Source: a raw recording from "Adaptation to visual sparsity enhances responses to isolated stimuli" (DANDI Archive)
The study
The authors image genetically targeted neurons of the motion-vision pathways in the optic lobe of living, head-fixed flies viewing light and dark patterns. They ask whether and how these neurons adapt to stimulus sparsity, that is, whether contrast changes are rare and isolated or dense.

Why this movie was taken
It is one of many recordings covering several cell types of the ON (brightening) and OFF (darkening) pathways. Here Mi1, ON-pathway medulla cells, express GCaMP6f (UAS-GC6f; R19F01; brighter = more calcium) in a female 2-7 days old. One two-photon plane, 930 nm excitation. Top: fluorescence. Bottom: difference from each pixel's median in this clip (grey none, white brighter, black dimmer). The clip is one minute, from 3.2 min into a 13 min recording: 195 frames, each averaging 4 raw frames, about 0.31 s apart at the stated 13 frames/s (the file also carries a conflicting rate of 3). Background subtracted, smoothed, fixed contrast; bleaching and residual motion not corrected by the preparers. Speckle is photon noise; paired black and white edges may be tissue motion; faint stripes may be stray stimulus light. Scale, orientation, and stimulus type and times are not recorded. The excerpt was not chosen for its content and may be uneventful.

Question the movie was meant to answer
Does calcium in Mi1 neurons change during visual stimulation, and if so where, when and in which direction?

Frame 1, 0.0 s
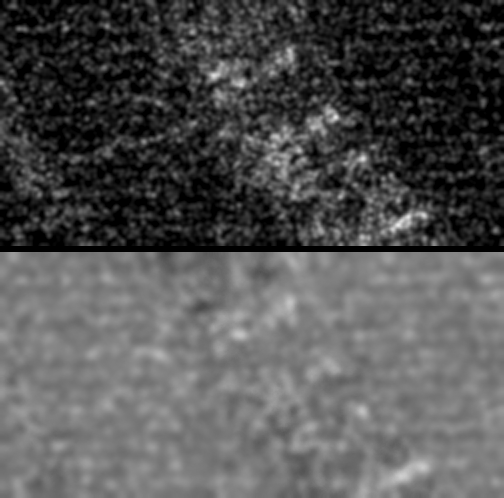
The labelled cells are Mi1 neurons, columnar cells of the medulla with one per visual column, so neighbouring cells view neighbouring points in space. From other work, Mi1 depolarizes to brightening: the lamina neuron L1 releases less glutamate when light increases, relieving inhibition through chloride channels. Mi1 then excites T4, the ON direction-selective cell, through acetylcholine in layer M10. Each Mi1 also arborizes in M1 and M5, where it takes up much of its input. GCaMP6f reports the calcium that follows depolarization, and the study asks whether that response depends on how rare or dense contrast changes are.

In this plane Mi1 arbors form an oblique band of separate clumps, probably one medulla layer cut across several columns. A thin neurite-like streak and a dim patch lie to one side, possibly axons and another layer, though the anatomy is not recorded.

Calcium is uneven across the band now. An elongated arbor at one end, and several smaller clumps along it, sit above their own clip medians, while most tissue is near median. That could be a local response to light, or spontaneous activity, but nearby dim patches leave slight tissue displacement possible. One frame cannot separate these, and the stimulus is unknown.

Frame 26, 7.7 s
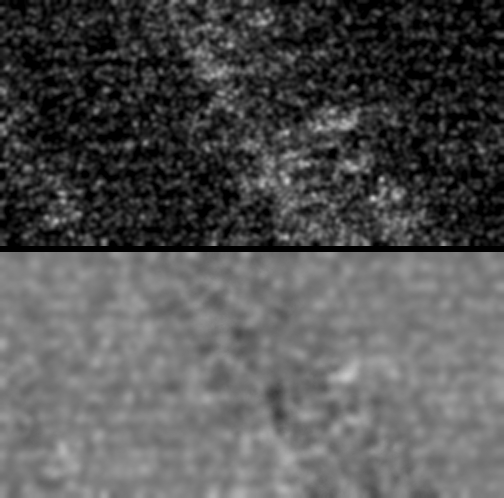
Mi1 calcium shows no coordinated change over these eight seconds, but one column probably has a brief transient of its own. A compact arbor near the band's lower end rises at 4.0 s, roughly doubles at 4.3-4.6 s and is back to its earlier level by about 5.5 s, while the mid-band and upper arbors stay near or below median. The single-column spread, the fixed position and a decay over about a second all suit GCaMP6f following one Mi1 cell as it depolarizes and repolarizes. A local brightening or spontaneous activity could drive it, and no wave passes to neighbouring columns.

The excess in the elongated arbor at the start peaks at 0.3 s and is mostly gone by 0.6-0.9 s, with a weak return at 1.5-1.8 s. The band holds its place to a small fraction of an arbor's width, so sideways movement explains little, although a change in depth could still alter brightness. The thin neurite also flickers. Neurites can brighten and dim with their own cell's calcium, so that flicker alone does not show movement. Without stimulus times, neither transient can be called a light response.

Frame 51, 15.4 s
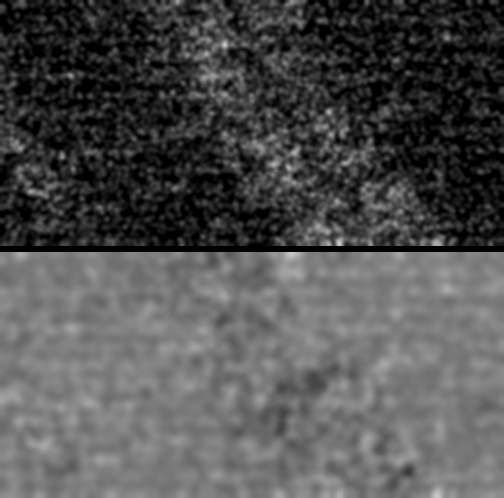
Mi1 calcium still shows no coordinated rise or fall across the columns; small local changes come and go. The lower arbors rise modestly between 12.0 and 12.9 s while the mid-band arbor sits a little below its median. At 13.5 s the pattern reverses: one edge of the mid-band arbor brightens with the upper end while most lower tissue is near median. The compact lower arbor rises again weakly at 14.5-14.8 s, and by 15.4 s most of the band is slightly below median.

A full-field brightening should raise all columns together, which these arbors do not do. Different columns could see different contrasts, and darkening could lower mid-band Mi1 calcium as L1 releases more glutamate. The mid-band arbor is below median at 10.2 s, near it at 11.7-12.0 s, briefly raised at 13.5 s and low again only from 15.1 s, so this is fluctuation, partly photon noise, more than a steady decline.

The band keeps its position, so sideways movement is a minor contributor, but small depth changes could still soften the upper clumps.

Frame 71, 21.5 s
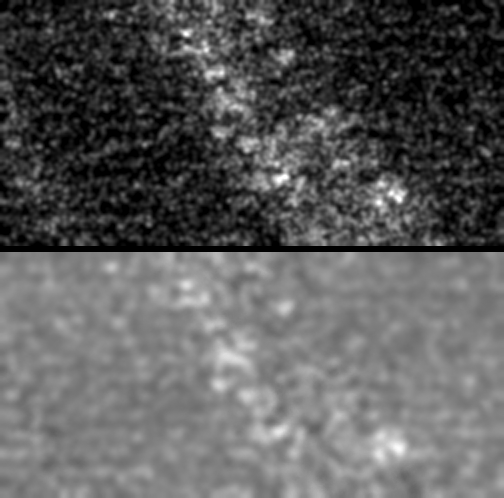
Mi1 calcium may now be rising in several columns together, the broadest increase so far. Until 18.5 s the arbors stay near or below their medians. A compact point on one edge of the mid-band brightens at 19.4 s, peaks at 19.7 s and fades over the next 0.6 s. The arbor at the band's upper end rises beside it at 19.7-20.0 s, while much of the remaining mid-band stays dim. Both are near median by 20.6 s. By 21.5 s a chain of clumps along one side of the band, plus the lower arbor, is above median.

If this is calcium, the point and upper arbor at 19.7 s suit one or two columns acting separately, and a brightening seen by many columns could produce the later rise: L1 releases less glutamate and its Mi1 partners depolarize within the same second. Spontaneous activity shared across columns would look similar.

The rise at 21.5 s has few dim partners, which argues against a simple sideways shift. A change in depth remains plausible, because the clumps also look sharper and could brighten by coming into the plane. With no stimulus times, an ON response is a possibility, not a finding.

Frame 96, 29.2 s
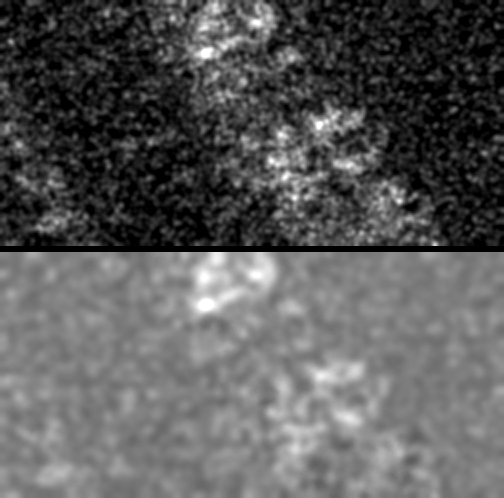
Mi1 calcium probably rises in separate, column-sized episodes. The excess at 21.5 s fades in the lower arbor by 22.2 s but persists in an arbor just below the band's upper end. The upper-end arbor then climbs for about 1.5 s from 22.5 s, more than doubles at 24.0 s and is near median by 24.9 s. A mid-band edge peaks one frame later, at 24.3 s, and fades more slowly. The lower clumps rise in turn at 26.5-27.4 s while the upper end is near or below median. The upper arbor climbs again from 28.3 s and is strong at 29.2 s, with a weaker rise mid-band.

A climb and decay over successive frames, in arbors that hold their position, is what GCaMP6f would show as Mi1 depolarizes and repolarizes, so calcium is more likely here than in the earlier flickers. Neighbours peaking at different times would fit local contrast changes or independent spontaneous activity more than one uniform flash.

The arbors look sharper and partly ring-like at 29.2 s and the side patch brightens, so a depth shift could still add to that rise. Without stimulus times, visual drive remains unproven.

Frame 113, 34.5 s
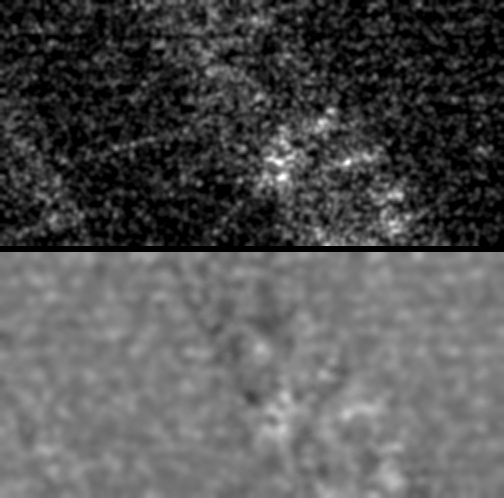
Mi1 calcium probably keeps rising in separate episodes, including the strongest upper-band rise so far. The upper-end arbor's excess declines unevenly after 29.5 s and never quite clears. A compact lower arbor surges at 30.8 s, to more than double, and decays over the next second. At 31.7 s the upper-end arbor and its neighbour both surge to over two and a half times their medians within one frame, with weaker rises mid-band and lower down. They decline through 32.0 and 32.3 s and are only slightly raised at 32.6 s. Mid-band and lower clumps lead at 33.2-33.8 s, and by 34.5 s most excess has gone.

The decay after 31.7 s takes about 0.9 s, which GCaMP6f can follow, so Mi1 depolarization in two neighbouring columns is likely. A local brightening or spontaneous activity could drive it. Columns viewing different contrasts could take turns like this, as could independent spontaneous activity.

The bright arbors keep their places, which argues against sideways movement; a depth change could still contribute. Faint stripes have come and gone throughout without following the arbors, so they cannot date a stimulus.

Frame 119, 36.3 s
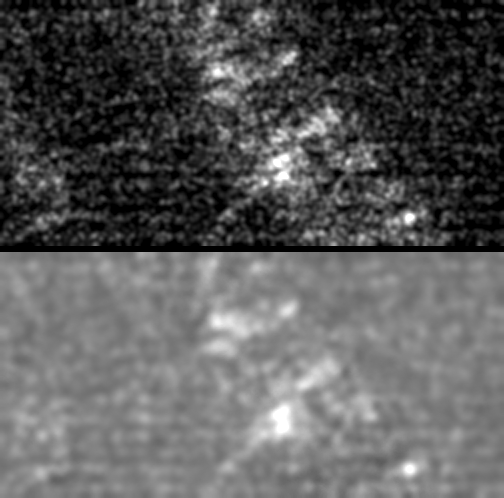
Mi1 calcium probably rises in at least two parts of the band together, after a local start. The mid-band arbor brightens sharply at its lower edge at 35.1 s while the upper arbors are close to median, then loses about half of that excess at 35.4 s. From 35.7 s an elongated arbor just below the band's upper end roughly doubles and stays there through 36.3 s. The mid-band holds its excess beside it and is strongest at 36.3 s. The upper-end arbor itself rises less, so the elongated arbor is probably a different column from the one that led at 29.2 s.

Three successive raised frames make single-frame noise an unlikely cause. Shared brightening, relayed through L1, could depolarize these columns together, but so could shared spontaneous activity. The lowest tissue is near median at 36.0 s, so the rise is not uniform.

At 36.3 s a thin process below the mid-band arbor becomes clearer, and a compact spot, possibly a varicosity, appears near the lower end. These could be newly sampled tissue, or fine branches brightening with calcium. The side neurite dims only to about its usual level. An ON response remains unproven.

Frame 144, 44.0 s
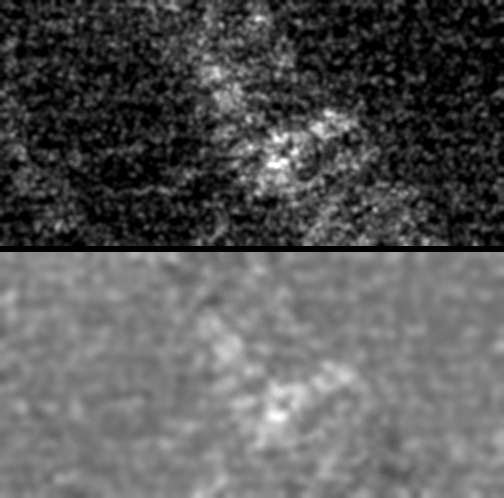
Mi1 calcium probably stays high for about six seconds in one column, the longest episode so far. The elongated arbor raised since 35.7 s climbs to 38.8 s, when it exceeds two and a half times its median, much as it did briefly at 31.7 s. It loses half its excess by 39.1 s, holds there until about 40.3 s and is at median by 41.8 s. The arbor at the band's upper end stays near median from 36.9 to 38.5 s, so the rise belongs to one column, not to the whole upper band. That spread, the fixed outline and the slow course favour calcium over any movement of the tissue.

Other columns keep their own timing. The mid-band edge fades by 38.2 s, the lowest clumps rise at 40.0-41.2 s, and the upper, mid-band and lower arbors rise modestly together at 42.8-43.4 s. This suits columns seeing different local contrasts, or independent spontaneous activity.

Beneath these episodes the whole band has brightened: even its quieter frames since 30 s exceed nearly all of the first 19 s. A sustained rise in Mi1 calcium or a slow drift into better focus could do this. Visual drive remains unproven.

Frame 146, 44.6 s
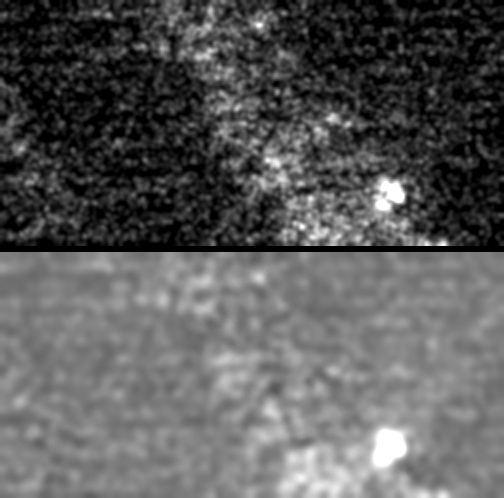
Mi1 calcium probably surges in one lower arbor, which becomes the brightest signal described so far. This compact arbor is near median at 44.0 s, about doubles at 44.3 s and more than triples by 44.6 s, keeping its position. It is the same place that flared at 4.6 and 30.8 s, so a recurrent local calcium transient in one Mi1 cell is more likely than a new bright object drifting into view. Diffuse tissue beside it brightens too, while a second spot at the field edge is strong at 44.3 s and mostly gone at 44.6 s.

GCaMP6f can rise this fast, and local brightening or spontaneous activity could drive it. Some depth change may add to it, because the mid-band arbor loses its sharp outline and the side neurite is weak through all three frames. Neurites also dim when their own cell's calcium is low, so that sign is not decisive.

The mid-band excess fades within these 0.6 s and the upper arbors rise only slightly, which argues against a response to a full-field flash. The spot's decay, gradual or abrupt, would help separate calcium from movement.

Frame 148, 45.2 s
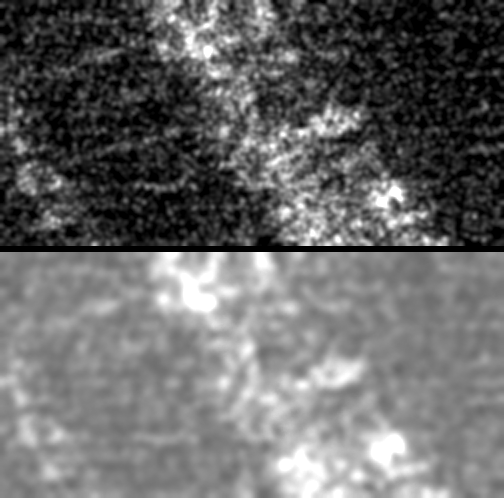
Mi1 signal rises across the whole band and the side patch within 0.6 s, the broadest increase so far. The upper end begins at 44.9 s, when the side patch is also already raised and the mid-band is near median. By 45.2 s the upper arbor is more than two and a half times its median, the mid-band and lower tissue have joined, and the side patch has roughly doubled.

Excess in so many places with little dim counterpart argues against sideways movement, and its confinement to labelled tissue argues against stray light. Widespread brightening relayed through L1 would depolarize many columns together. Shared spontaneous activity, or arousal if the fly is moving, could do the same; in other work octopamine alters Mi1 responses. Movement in depth could also brighten every part of the tissue at once.

The compact lower spot loses only a little between 44.6 and 45.2 s. The side neurite brightens with the arbors, as it would if calcium rose throughout these cells or if they came into better focus. Whether the broad rise decays no faster than GCaMP6f allows should help separate those causes.

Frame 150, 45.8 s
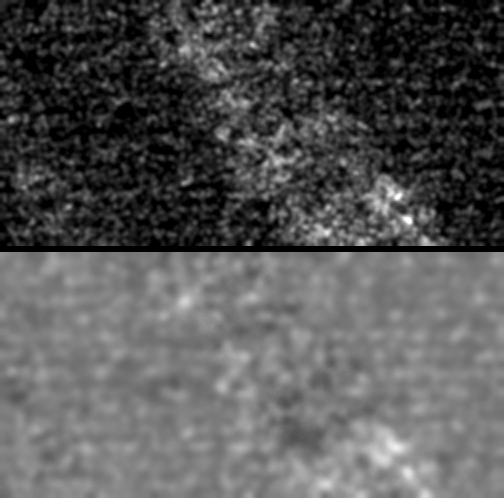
Mi1 tissue does not hold the broad rise, and the fall is too fast to be calcium alone. The band loses about a third of its excess between 45.2 and 45.5 s, then roughly two thirds of the rest by 45.8 s, when the upper and mid-band arbors and the side patch are near median or slightly below.

GCaMP6f lets go of calcium at about 2.3 per second in vitro (PMC6079023), so close to half of any excess should remain one frame later even if Mi1 cleared its calcium at once. Mi1 columns in two other flies of this study almost never lose more than about half in one frame. The second step here exceeds that, and the arbors lose their sharp outlines with it, so leaving a favourable depth probably contributed. Repolarization after a short shared episode may still account for part.

The compact lower spot behaves differently. It holds through 45.5 s, then drops by about half at 45.8 s, with smaller bright points along the lower flank. That loss is near the fastest the indicator allows, so a local calcium transient on a moving plane fits. An ON response remains unproven.

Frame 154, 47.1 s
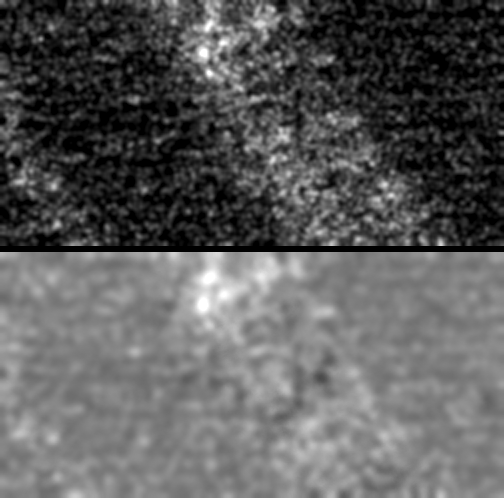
Mi1 signal rises again, briefly across several regions and then mainly in the upper arbor, after a dip that a change of depth may have deepened. The upper and mid-band arbors sit slightly below median at 46.2 and 46.5 s. The upper-end arbor then brightens abruptly at 46.8 s, when the side patch and lower tissue rise by a similar fraction. At 47.1 s the upper arbor is still higher, more than double its median, while the side patch and lower tissue hold and the mid-band stays near median.

Local brightening relayed through L1 could depolarize the upper column most, as could uneven spontaneous activity. Two raised frames with little dim counterpart argue against noise or sideways movement. A depth change still fits, because the upper arbor is reduced to a thin oblique process at 46.2 s, its bright points rearrange between 46.8 and 47.1 s, and the side patch belongs to separate tissue that brightens with it.

The lower spot fades in place through 46.5 s, over a course GCaMP6f can follow, and then changes little while the upper arbor surges. The band is not acting as one unit. An ON response remains unproven.

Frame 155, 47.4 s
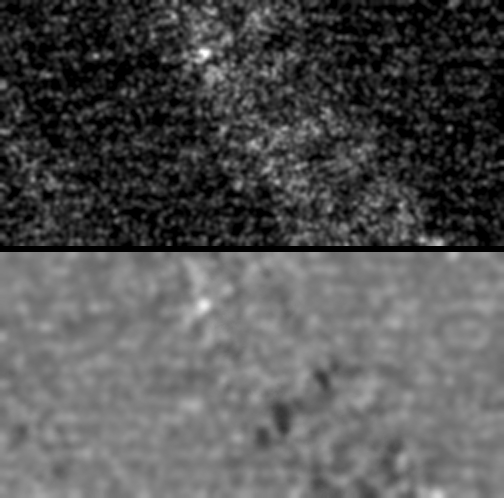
Mi1 tissue falls back within one frame, and most of that fall is probably movement, not calcium. The band loses about four fifths of its excess between 47.1 and 47.4 s, more than GCaMP6f should lose in that time even if calcium vanished at once. The band also slips sideways slightly here. Most of the upper arbor and its neighbouring clump return close to median, while one compact point, perhaps a varicosity, stays bright. Calcium lingering in one Mi1 site could do that, but so could a plane that now keeps only that site in focus.

Small patches along the mid-band drop clearly below median, deepening faint dips already present at 47.1 s. Darkening in those columns could lower Mi1 calcium through L1 glutamate, and in other work driving L1 does lower it (PMC6079023). Such compact losses, with lower clumps dimming in the same frame, better suit arbors leaving the plane. Neither the fall nor the dips can be tied to a stimulus.

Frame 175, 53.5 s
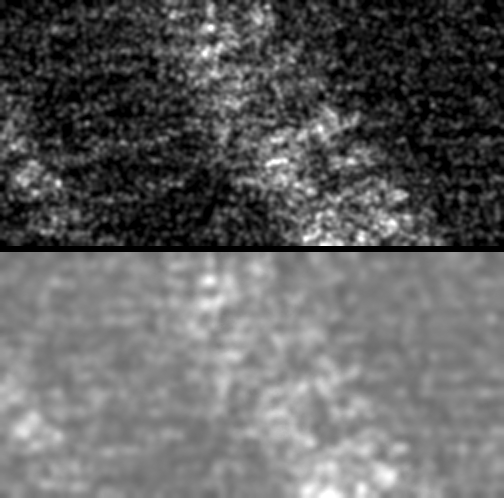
Mi1 signal doubles across nearly all the labelled tissue at 53.5 s, within one frame, after almost six seconds of low signal everywhere. The upper, mid-band and lower arbors all rise together, and the side patch roughly doubles, as it did at 45.2 s. Widespread brightening through L1, shared spontaneous activity or arousal could depolarize many columns at once, but so could a return of the tissue to a favourable plane.

The low period supports that last reading in part. From 47.7 to 53.2 s the upper arbors, side patch and neurites dim along with the mid-band, the arbors lose definition, and until about 50 s the band sits slightly displaced. The band's signal is about a tenth below that of the quiet first 19 s, so this is mostly a return from the raised level of 30-46 s, and a lasting offset in position probably deepened it. Lower Mi1 activity during darkness remains possible.

Only the lower clumps break the quiet: they surge at 48.3-48.6 s and are gone by 48.9 s, in the place that flared before. They can act separately, though the one-frame loss is again very fast. An ON response remains unproven.

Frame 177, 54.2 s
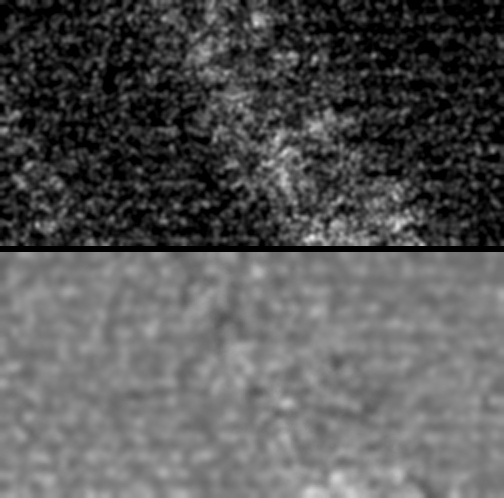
Mi1 calcium may fall back across most columns within about 0.6 s, ending the broad rise at 53.5 s. The decline is stepped: at 53.8 s the upper arbor, mid-band, lower clumps and side patch are all still above median but weaker, and by 54.2 s the upper and mid-band arbors are close to median. The lowest tissue keeps a modest excess.

Two successive raised frames make single-frame noise unlikely, and this graded fall, about a quarter and then half of what remained, stays within what GCaMP6f allows as Mi1 repolarizes, unlike the steep drop after 45.5 s. A brief brightening shared through L1 would fit, as would spontaneous activity or arousal. The slower lowest tissue could view a different contrast, consistent with its separate surge at 48.3 s.

Movement may still contribute: the upper arbor's bright points become an oblique streak at 53.8 s, and the mid-band arbor changes outline by 54.2 s, beside small dim patches. A drift in depth could therefore mimic part of the decay, and visual drive remains unproven.

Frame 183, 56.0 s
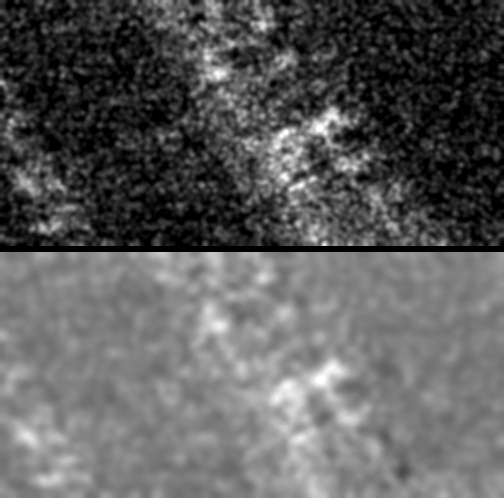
Mi1 signal rises twice more across many columns, with a fall between that is too fast for calcium alone. The side patch leads at 54.8 s, nearly doubling, with smaller rises in the upper arbor, mid-band and lowest tissue. At 55.1 s the upper arbor is stronger and the lower tissue joins, while the side patch weakens. About three fifths of the band's excess is gone one frame later, at 55.4 s, and by 55.7 s the upper and mid-band arbors are slightly below median. At 56.0 s the mid-band surges, with clear rises in the upper arbors and the side patch again close to double.

Repeated brightening through L1 could drive such rises, but GCaMP6f should keep about half its excess over one frame, so movement in depth probably shapes the fall. The neurite dims from 55.1 to 55.7 s along with the arbors, which either cause would produce. The surge at 56.0 s comes with a sharply ring-like mid-band and a dimming spot on the lower flank, so refocusing may inflate it.

With 53.5 s, broad rises come roughly 1.3 s apart. Rhythmic movement, spontaneous activity or a repeated stimulus could pace them; three episodes cannot establish a rhythm.

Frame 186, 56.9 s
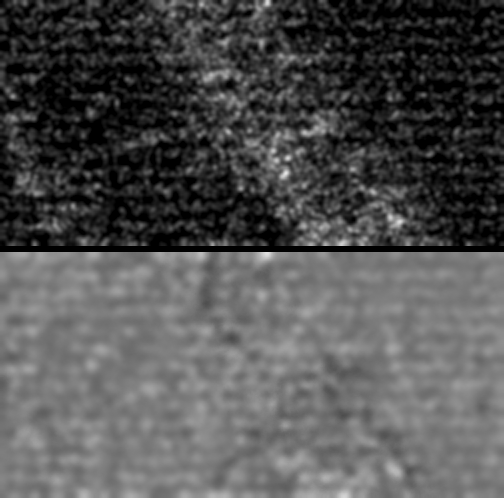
Mi1 signal peaks across most columns at 56.3 s, then falls back within about 0.6 s. The mid-band surge of 56.0 s spreads into a broader rise through the upper and lower band, with the side patch still at about twice its median. Roughly two fifths of the band's excess is gone by 56.6 s, a pace GCaMP6f can follow. By 56.9 s three quarters of what remained has gone in a single frame, which it should not. Most arbors are then slightly below median with small dim patches, and only the lowest tissue keeps a trace of excess.

The neurite brightens at 56.3 s and is clearest at 56.6 s, after the arbors have begun to dim. It lies in a single cell or a few, so this could be calcium in those Mi1 neurites outlasting the arbors, or a plane moving onto them. The second possibility fits the steep last step, so depth probably adds to this fall, while the rise itself could still hold calcium.

The faint stripes are strong at 56.9 s, but equally strong ones have come and gone all minute without relation to the arbors, so they say nothing about the stimulus here. An ON response remains unproven.

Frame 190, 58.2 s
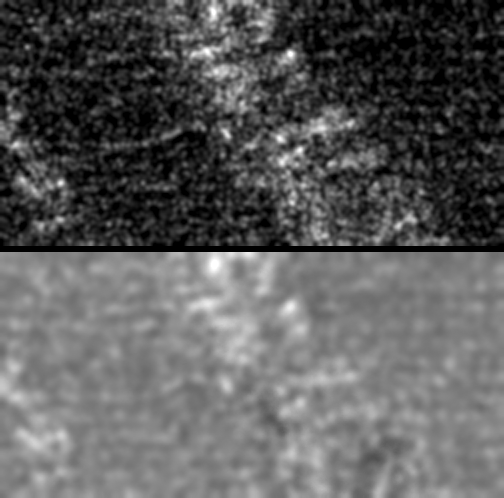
Mi1 signal sits low across the band for three frames, then rises abruptly. From 57.2 to 57.8 s the upper, mid-band and lower arbors are all below their clip medians, while the side patch stays near its own. The median includes the long raised period, so this is only slightly below the level of the quiet first 19 s and is weak evidence that Mi1 calcium was driven down. At 58.2 s the upper arbors and the side patch nearly double, the upper part of the mid-band rises modestly, and the lower arbor becomes mixed bright and dim.

Darkening could lower Mi1 calcium through L1 glutamate, and a later brightening could raise it, but no stimulus is timed here.

Focus offers a competing account: the arbors are blurred through the dip, then they sharpen within one frame as the neurite brightens. The neurite could brighten with its cell's calcium, but the lower arbor's paired signs suggest displacement. Nearly two seconds separate this rise from the 56.3 s peak, weakening the 1.3 s rhythm. An ON response remains unproven.

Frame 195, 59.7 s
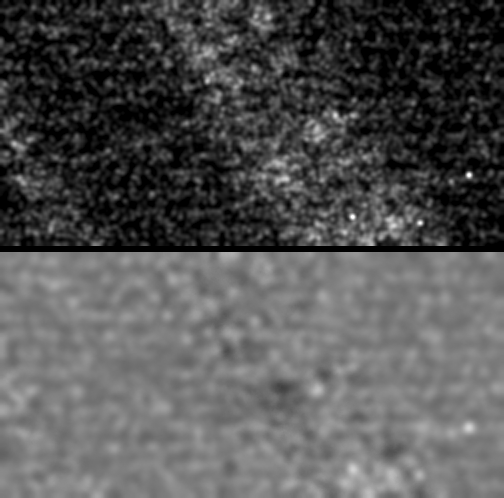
Mi1 signal falls, rises once more across many columns, then falls again. The surge of 58.2 s is almost unchanged in the upper arbors at 58.5 s, then mostly disappears in one step by 58.8 s, leaving some excess only in the lowest tissue. At 59.1 s the upper, mid-band and lowest tissue and the side patch all brighten. At 59.4 s the side patch has lost about half its excess and the others are a little weaker, and by 59.7 s nearly everything is close to median. Isolated bright points at 59.7 s are probably noise.

Two-frame rises in so many arbors could be shared brightening through L1, spontaneous activity or arousal. But both falls remove three fifths or more of the band's excess within a frame, faster than GCaMP6f should allow, and the side patch and neurite rise and fall with the band. Movement in depth therefore probably shapes this sequence. A 0.9 s gap further weakens the 1.3 s rhythm.

Over the minute, column-sized episodes ride on a broad elevation from about 21 to 46 s. After a low period, tissue-wide pulses follow from 53.5 s. None can be tied to a stimulus.

